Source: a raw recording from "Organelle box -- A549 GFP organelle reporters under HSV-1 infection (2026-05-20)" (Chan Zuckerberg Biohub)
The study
Live A549 human lung adenocarcinoma cells, each well carrying one GFP-tagged organelle marker, were left uninfected or infected with mCherry-tagged herpes simplex virus 1 (HSV-1) at MOI 3 and imaged by spinning-disk confocal.

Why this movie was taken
It is one field of uninfected control well A2, one of 9 control fields with this marker, for comparison with 16 infected fields (well B2). Nobody chose it for what it shows. Top left: GFP-GOLGA2, a Golgi marker, as a maximum projection that may not span the cells' whole depth. Top right: label-free phase reconstructed from brightfield, one plane. Bottom left: the virus's mCherry channel, one plane; no virus was added to this well. Bottom right: Hoechst (DNA), one plane. There are 8 frames, every 3 h from 0 to 21 h after virus was added to the infected wells; cells can move, divide or detach unseen between frames. Scale 0.349 µm per pixel. Fluorescence is reduced in size, with fixed contrast and gamma 0.7; the brightest parts can saturate. Bleaching, drift and focus are uncorrected. Fields of one well may overlap and are not independent replicates.

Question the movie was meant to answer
Without virus, what do the Golgi marker, cell outlines, nuclei and mCherry channel look like over 21 h, and does anything change, as a baseline for the infected wells?

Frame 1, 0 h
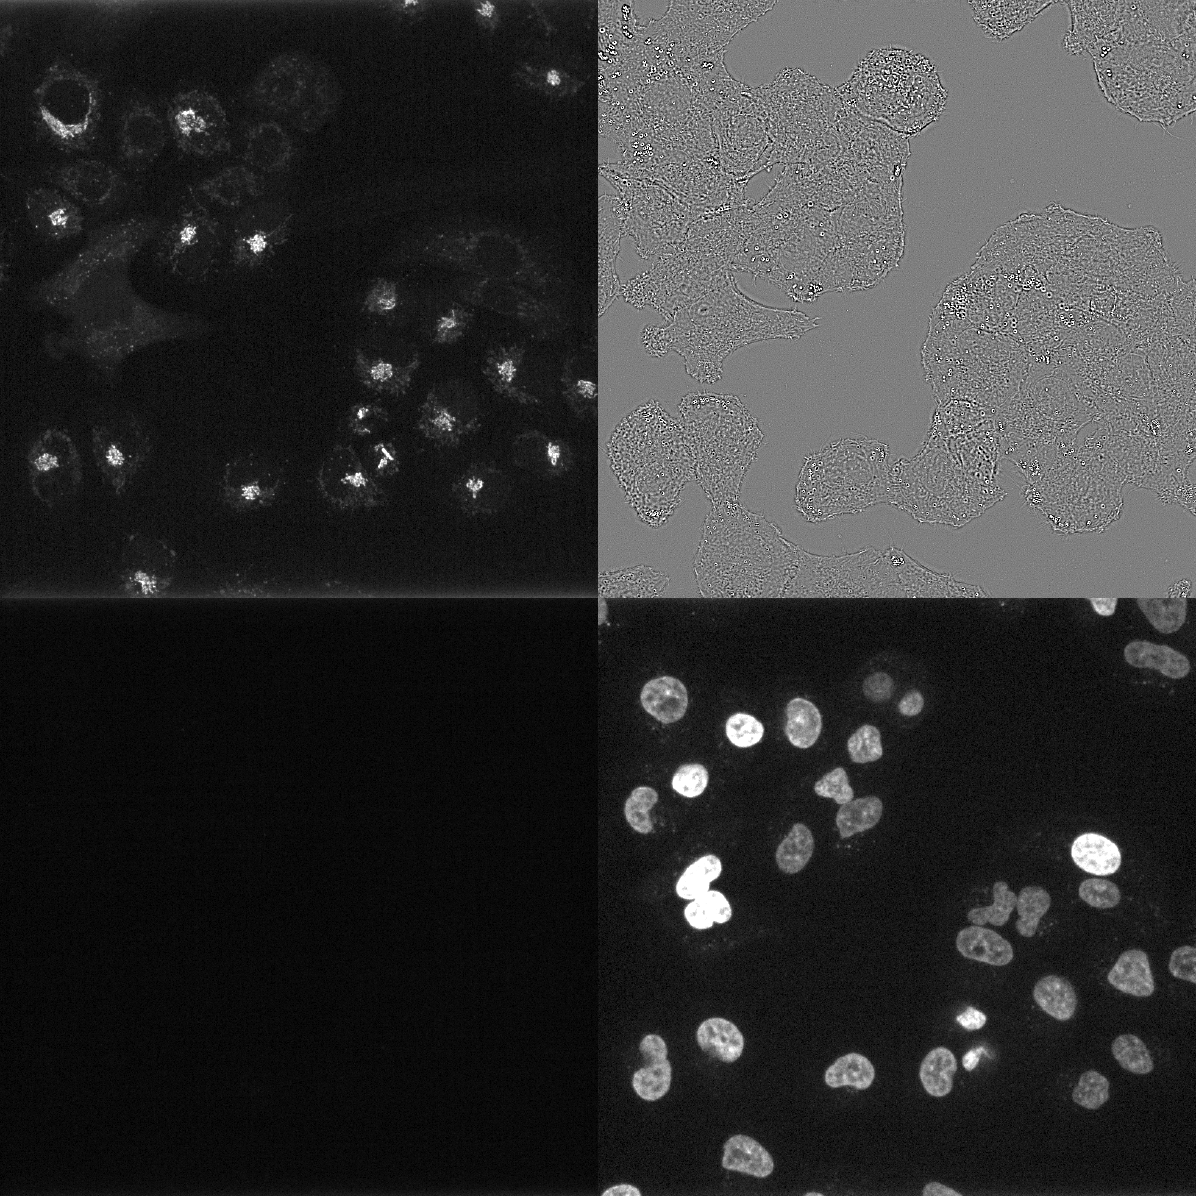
These are A549 lung epithelial cells growing as spread, cohesive islands with free edges. GOLGA2 (GM130) is a cis-Golgi matrix protein that helps tether incoming vesicles and link stacks into a ribbon, which dynein normally gathers near the centrosome. Other work shows that the ribbon disperses in mitosis and reassembles in daughter cells, and that HSV-1, which uses Golgi-related membranes for envelopment, can fragment it. This uninfected field shows how much Golgi variation arises without virus.

At 0 h most cells hold a compact, juxtanuclear Golgi, consistent with interphase. The population is already mixed: one cell at the upper left wraps its Golgi around much of its nucleus, and several cells have only faint, diffuse or perinuclear marker. Many of these have the brightest Hoechst nuclei, including a spread cell with two apposed, lobed nuclei, so they may be a subpopulation differing in reporter expression and dye retention; low signal alone does not prove Golgi loss. Two small, bright, irregular nuclei lie close together at the edge of the large island, each beside a small, compact Golgi, probably daughters of a recent division. A rounded, low-GOLGA2 profile on the upper island holds two small nuclei, one dim and probably above the focal plane, so it may be another recently divided pair that has not yet spread. The mCherry channel is dark, as expected.

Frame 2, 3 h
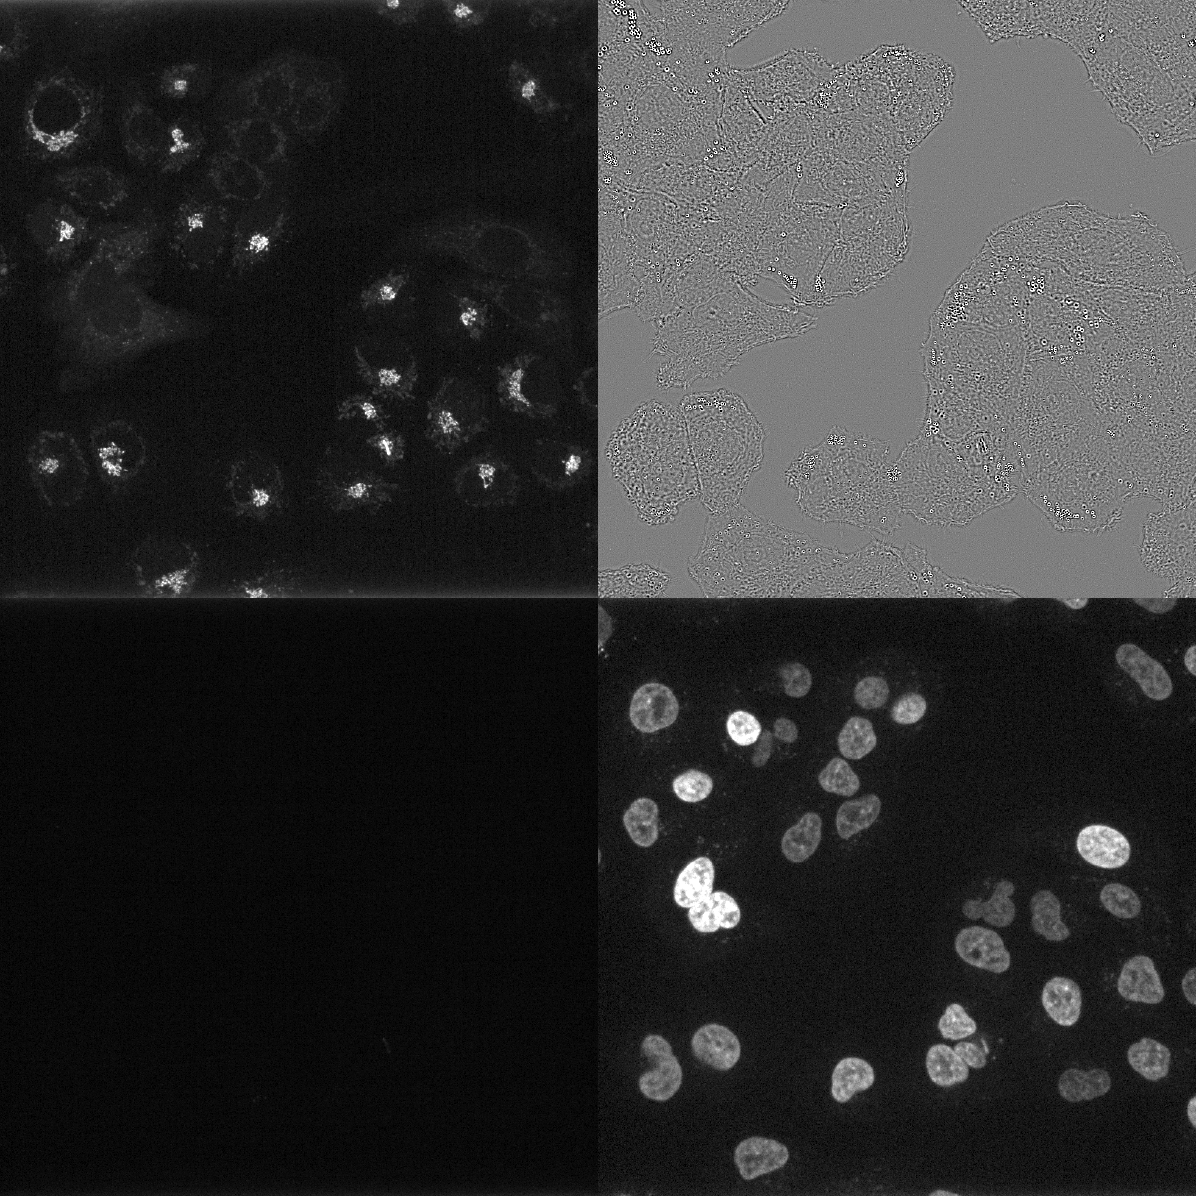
The control cells keep cycling and spreading. Beside the large island's edge, the two small, bright nuclei have become larger, dimmer and more evenly textured, as expected when daughters decondense chromatin and rebuild interphase nuclei, which supports the division inferred earlier. In the upper island, a cell with one nucleus and one Golgi has probably divided unseen: two compact Golgi now lie there, one by a single nucleus and one by two small, dim nuclear profiles, perhaps a lobed or split daughter nucleus. The rounded profile has flattened into the island. Its two nuclei have enlarged and a cell border now seems to run between them, with GOLGA2 still faint on both sides, which supports a low-GOLGA2 daughter pair spreading after division.

Elsewhere the Golgi stays juxtanuclear, opening into a crescent in some cells, while the bright-Hoechst, low-GOLGA2 cells, including the binucleate one, persist as a stable subset. A faint mCherry streak coincides with a thin Hoechst-channel fibre beside the lower daughter. The same bar shows in the GFP channel, so it is probably autofluorescence, which may also have sharpened that daughter's "Golgi" at 0 h.

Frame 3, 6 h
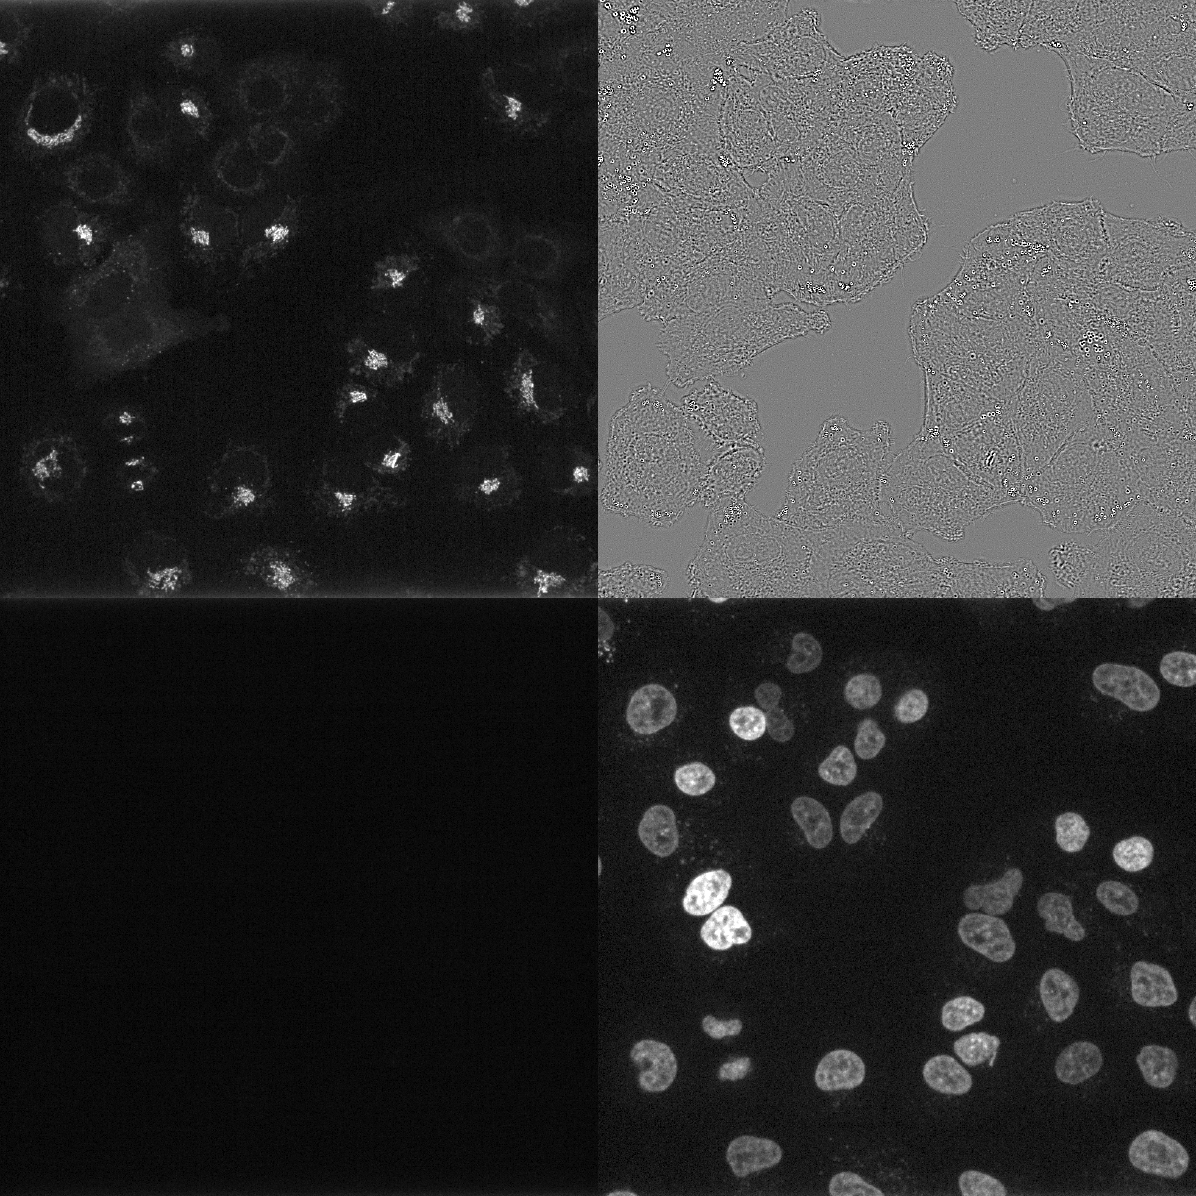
Two cells have divided since 3 h, one caught while its daughters are still rebuilding. In the two-cell island, one large, spread cell has become two small cells with compact, irregular nuclei, consistent with late telophase or very early G1. Four small GOLGA2 clusters lie in a row, apparently two flanking each daughter nucleus, where the parent had one Golgi. In other cultured cells, the Golgi dispersed in mitosis first reforms as two bodies per daughter, which microtubules later help unite. That probably explains this pattern, so a fragmented Golgi here reflects division, not virus or damage.

In the large island, a bright-Hoechst, low-GOLGA2 cell has been replaced by two smaller, dimmer nuclei, each with faint perinuclear marker. Low-GOLGA2 cells can therefore divide, and both daughters stay low, which fits inherited weak reporter expression better than a failing cell. The binucleate cell persists, and most neighbours keep compact juxtanuclear Golgi. The mCherry channel remains dark.

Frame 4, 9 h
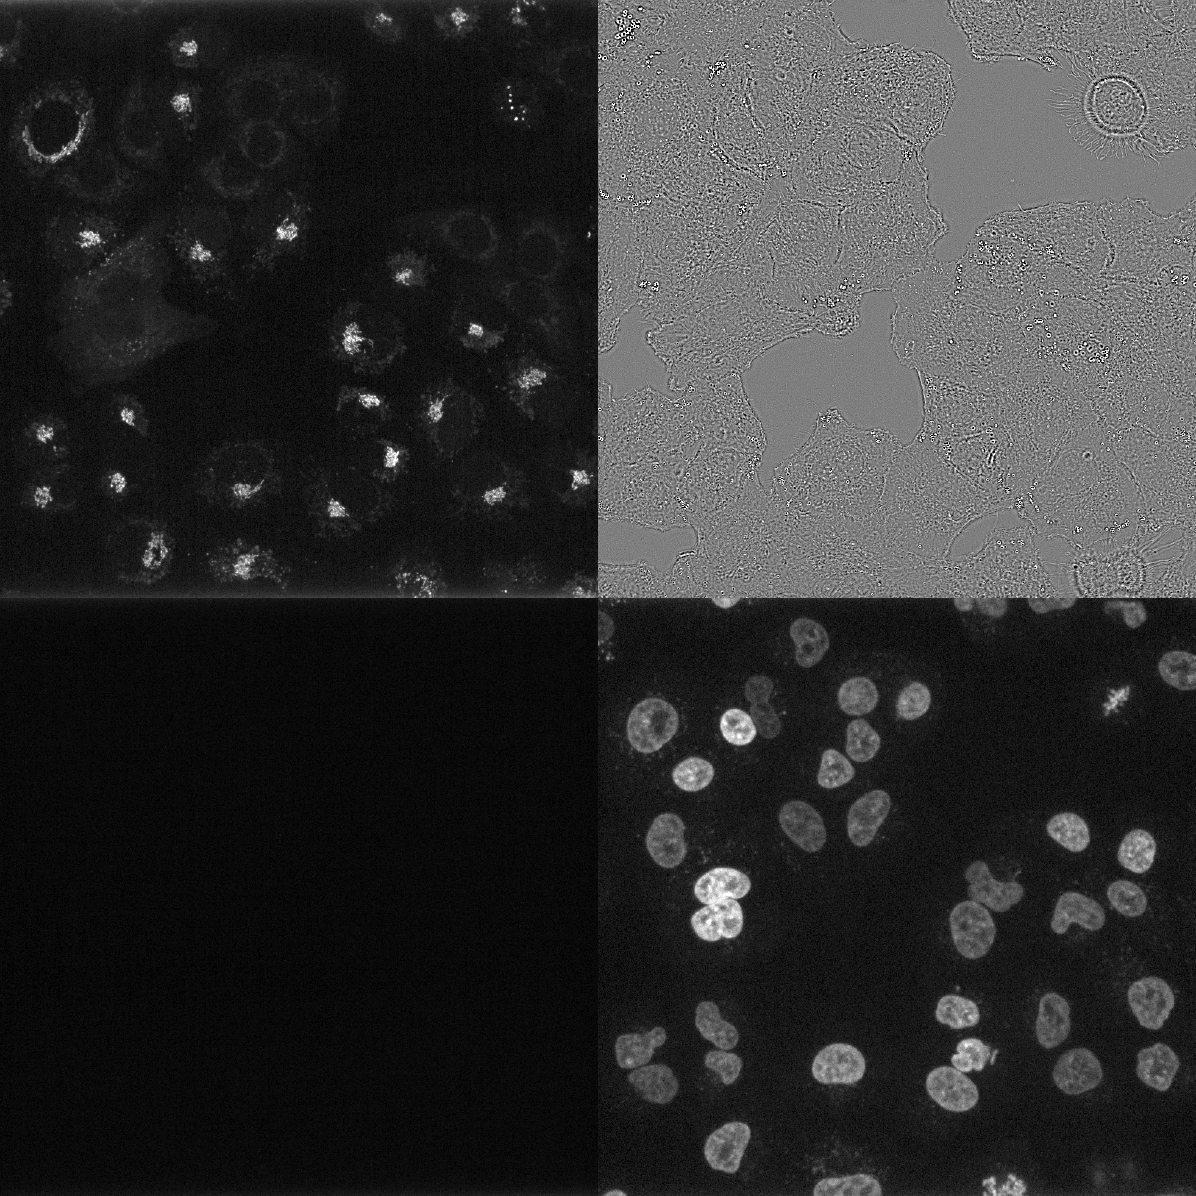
The control cells keep dividing, and the Golgi is seen both breaking down and reuniting. The large, spread cell at the upper-right island's edge has rounded up, anchored by radiating retraction fibres, and its chromosomes have condensed into a ragged plate, as in late prometaphase or metaphase. Its compact Golgi is now a few bright GOLGA2 spots. In other cells, CDK1 phosphorylates GOLGA2, which promotes importin-α binding and blocks its tethering partner p115, so vesicles stop fusing and the Golgi breaks up [PMC6754406]; this is probably the case here. At the lower edge, a cell has become a rounded doublet on retraction fibres, with two blurred chromatin masses and only faint, scattered GOLGA2, so it is probably in late mitosis or cytokinesis above the focal plane. A flatter neighbour has clumped chromatin and GOLGA2 already dispersed into puncta, as in early mitosis.

In the former two-cell island, the newborn daughters have enlarged, decondensed nuclei and one compact Golgi each, supporting the reading that their paired clusters were reassembling. Their neighbour has divided unseen, giving two nuclei, each with its own Golgi. Spreading cells now bridge the gap between the two main islands. The mCherry channel stays dark.

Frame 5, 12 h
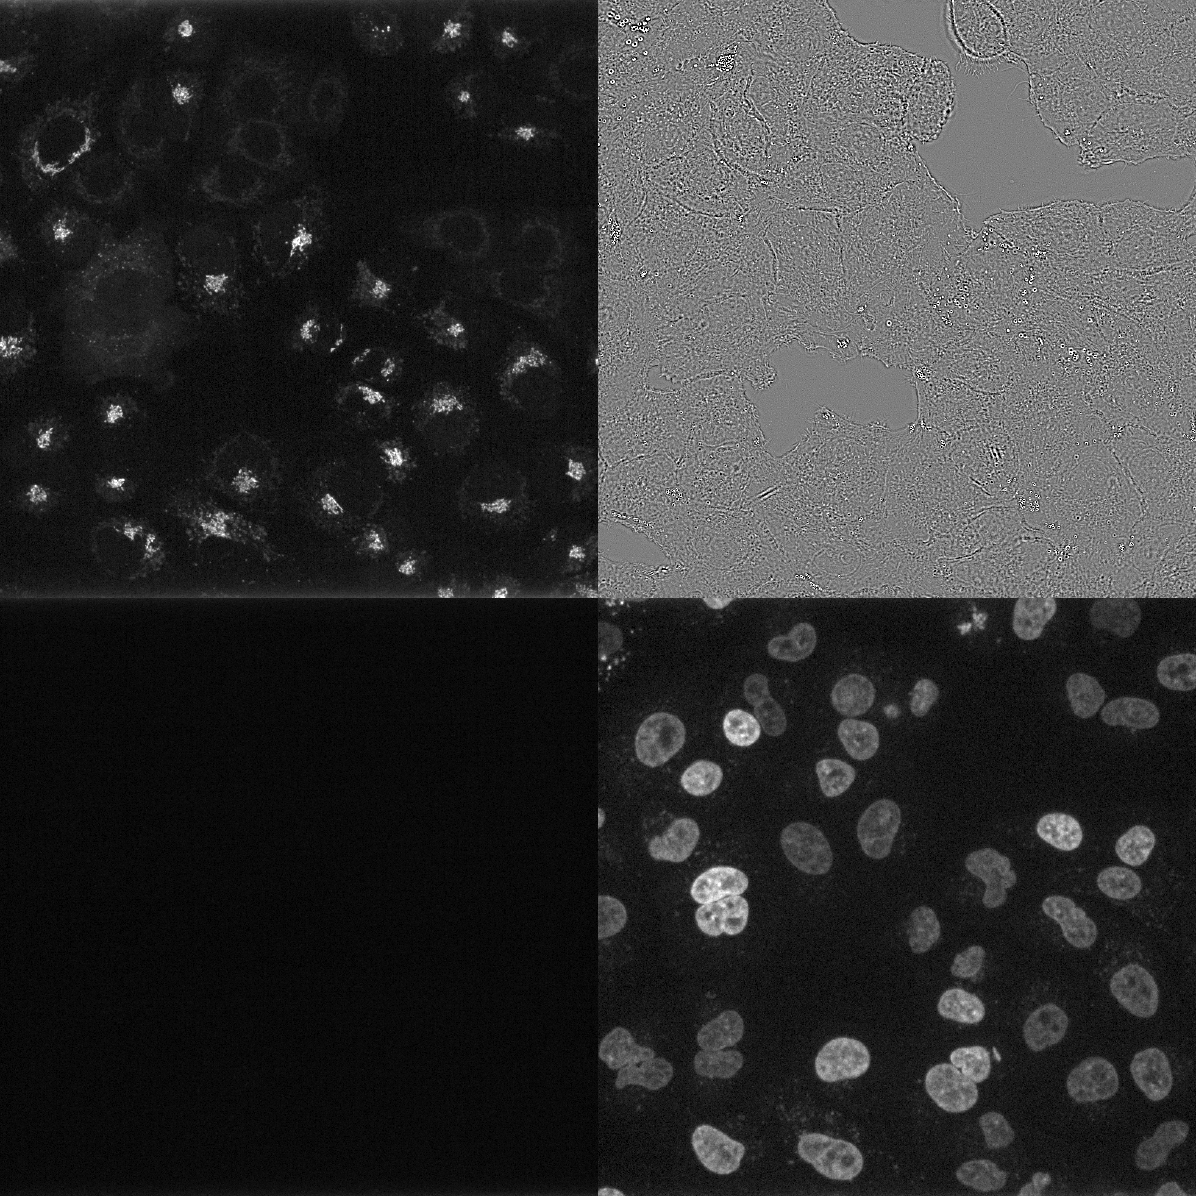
One control cell has now recovered its Golgi after mitotic breakdown, while others enter mitosis. The metaphase cell at the upper-right edge has become two flattened daughters with smooth interphase nuclei, and its few GOLGA2 spots have given way to one compact juxtanuclear Golgi in each. Since that cell still had an intact Golgi at 6 h, breakdown and recovery together took no more than 6 h. At the central gap, one large nucleus has been replaced by two small ones, each apparently flanked by two GOLGA2 clusters. This repeats the 6 h pattern, so it is probably another early-G1 pair that has not yet reunited its Golgi.

At the top edge, a newly rounded cell with retraction fibres has clumped chromosomes and only faint GOLGA2 puncta, as in mitosis. The clumped-chromatin cell at the lower edge has probably divided, leaving two small nuclei, each with a Golgi.

Spreading and proliferation keep closing the culture: cell-free area has fallen from about 10% of the field at 9 h to 6%. One low-GOLGA2 edge cell has a smaller nucleus beside a small, dim Hoechst body, perhaps its out-of-focus sister after a division, though a fragment is possible; death is not established. The binucleate cell persists, and mCherry stays dark.

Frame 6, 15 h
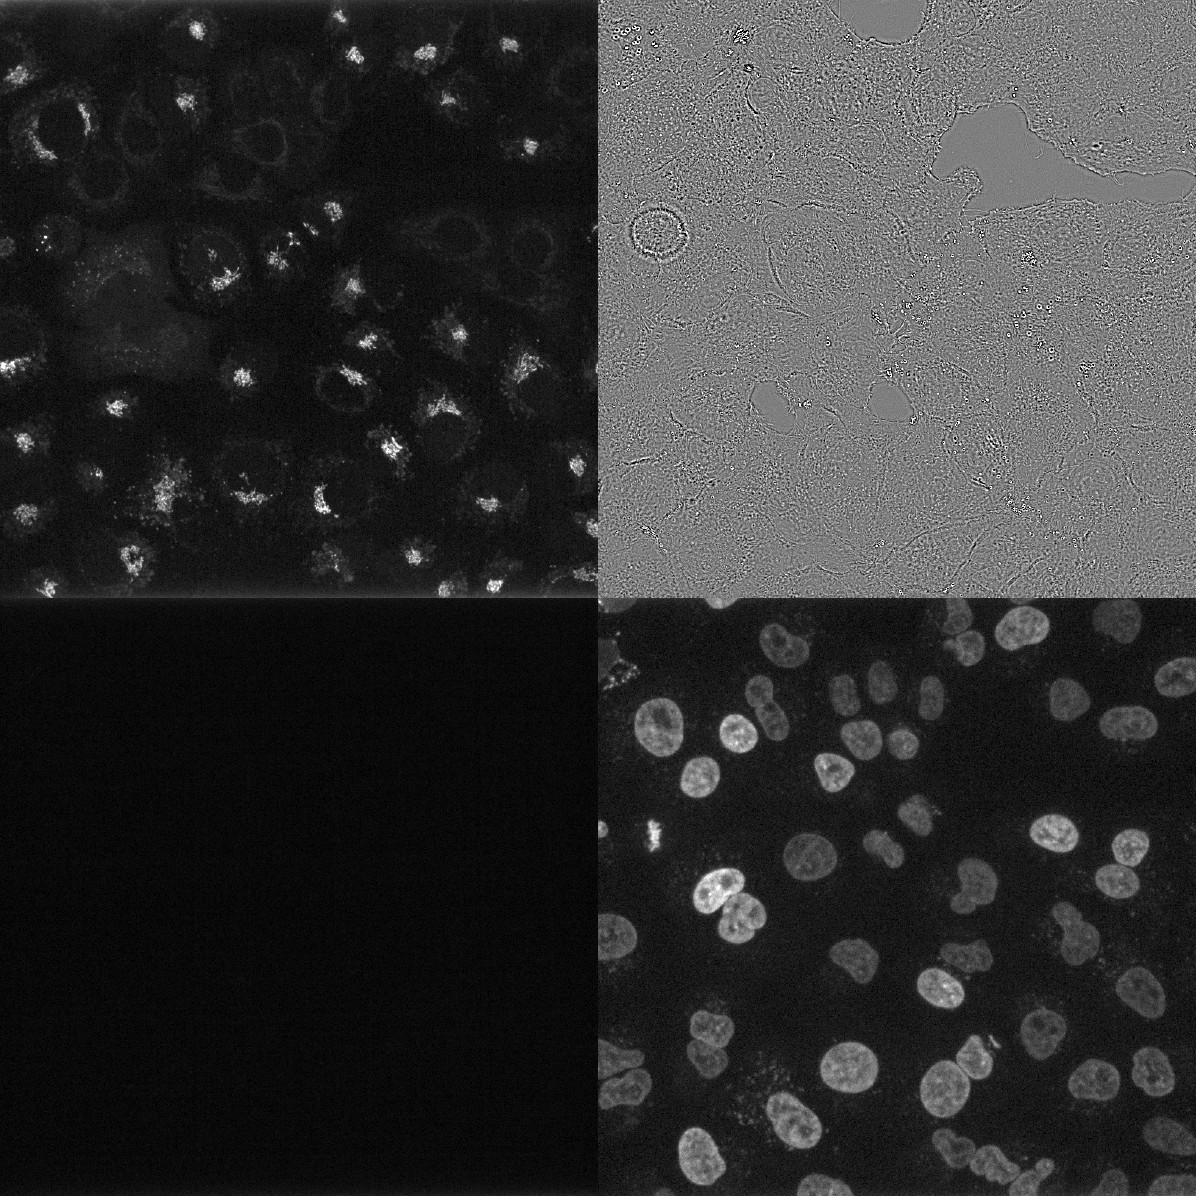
The control culture keeps cycling, with cells entering and leaving mitosis within 3 h. An upper-left cell with a compact Golgi at 12 h has rounded up. Its chromosomes form a bright, narrow plate, as in metaphase, and only a few GOLGA2 spots remain. The clumped-chromosome cell at the top edge has flattened into two daughters, each with a compact Golgi. In the island's centre, another cell has divided unseen. Each daughter has a main GOLGA2 cluster on its outer side and smaller pieces on the side facing its sister, the same paired pattern as at 6 and 12 h. In other cells one of the two reforming bodies lies near the midbody and the other near the centrosome [PMC5879097].

The central-gap pair has moved apart, each nucleus now beside one main Golgi cluster, supporting reunion. One low-GOLGA2 nucleus has become two, both with faint marker, again fitting inherited low expression. A small nucleus now lies where the dim Hoechst body was, which favours a daughter over a fragment. Without dividing, the cell with the wrapped Golgi has split it into two arcs on opposite sides of its nucleus, so the Golgi also reorganises without a division.

Spreading cells have bridged the central gap, leaving two small holes. The binucleate cell persists and mCherry stays dark.

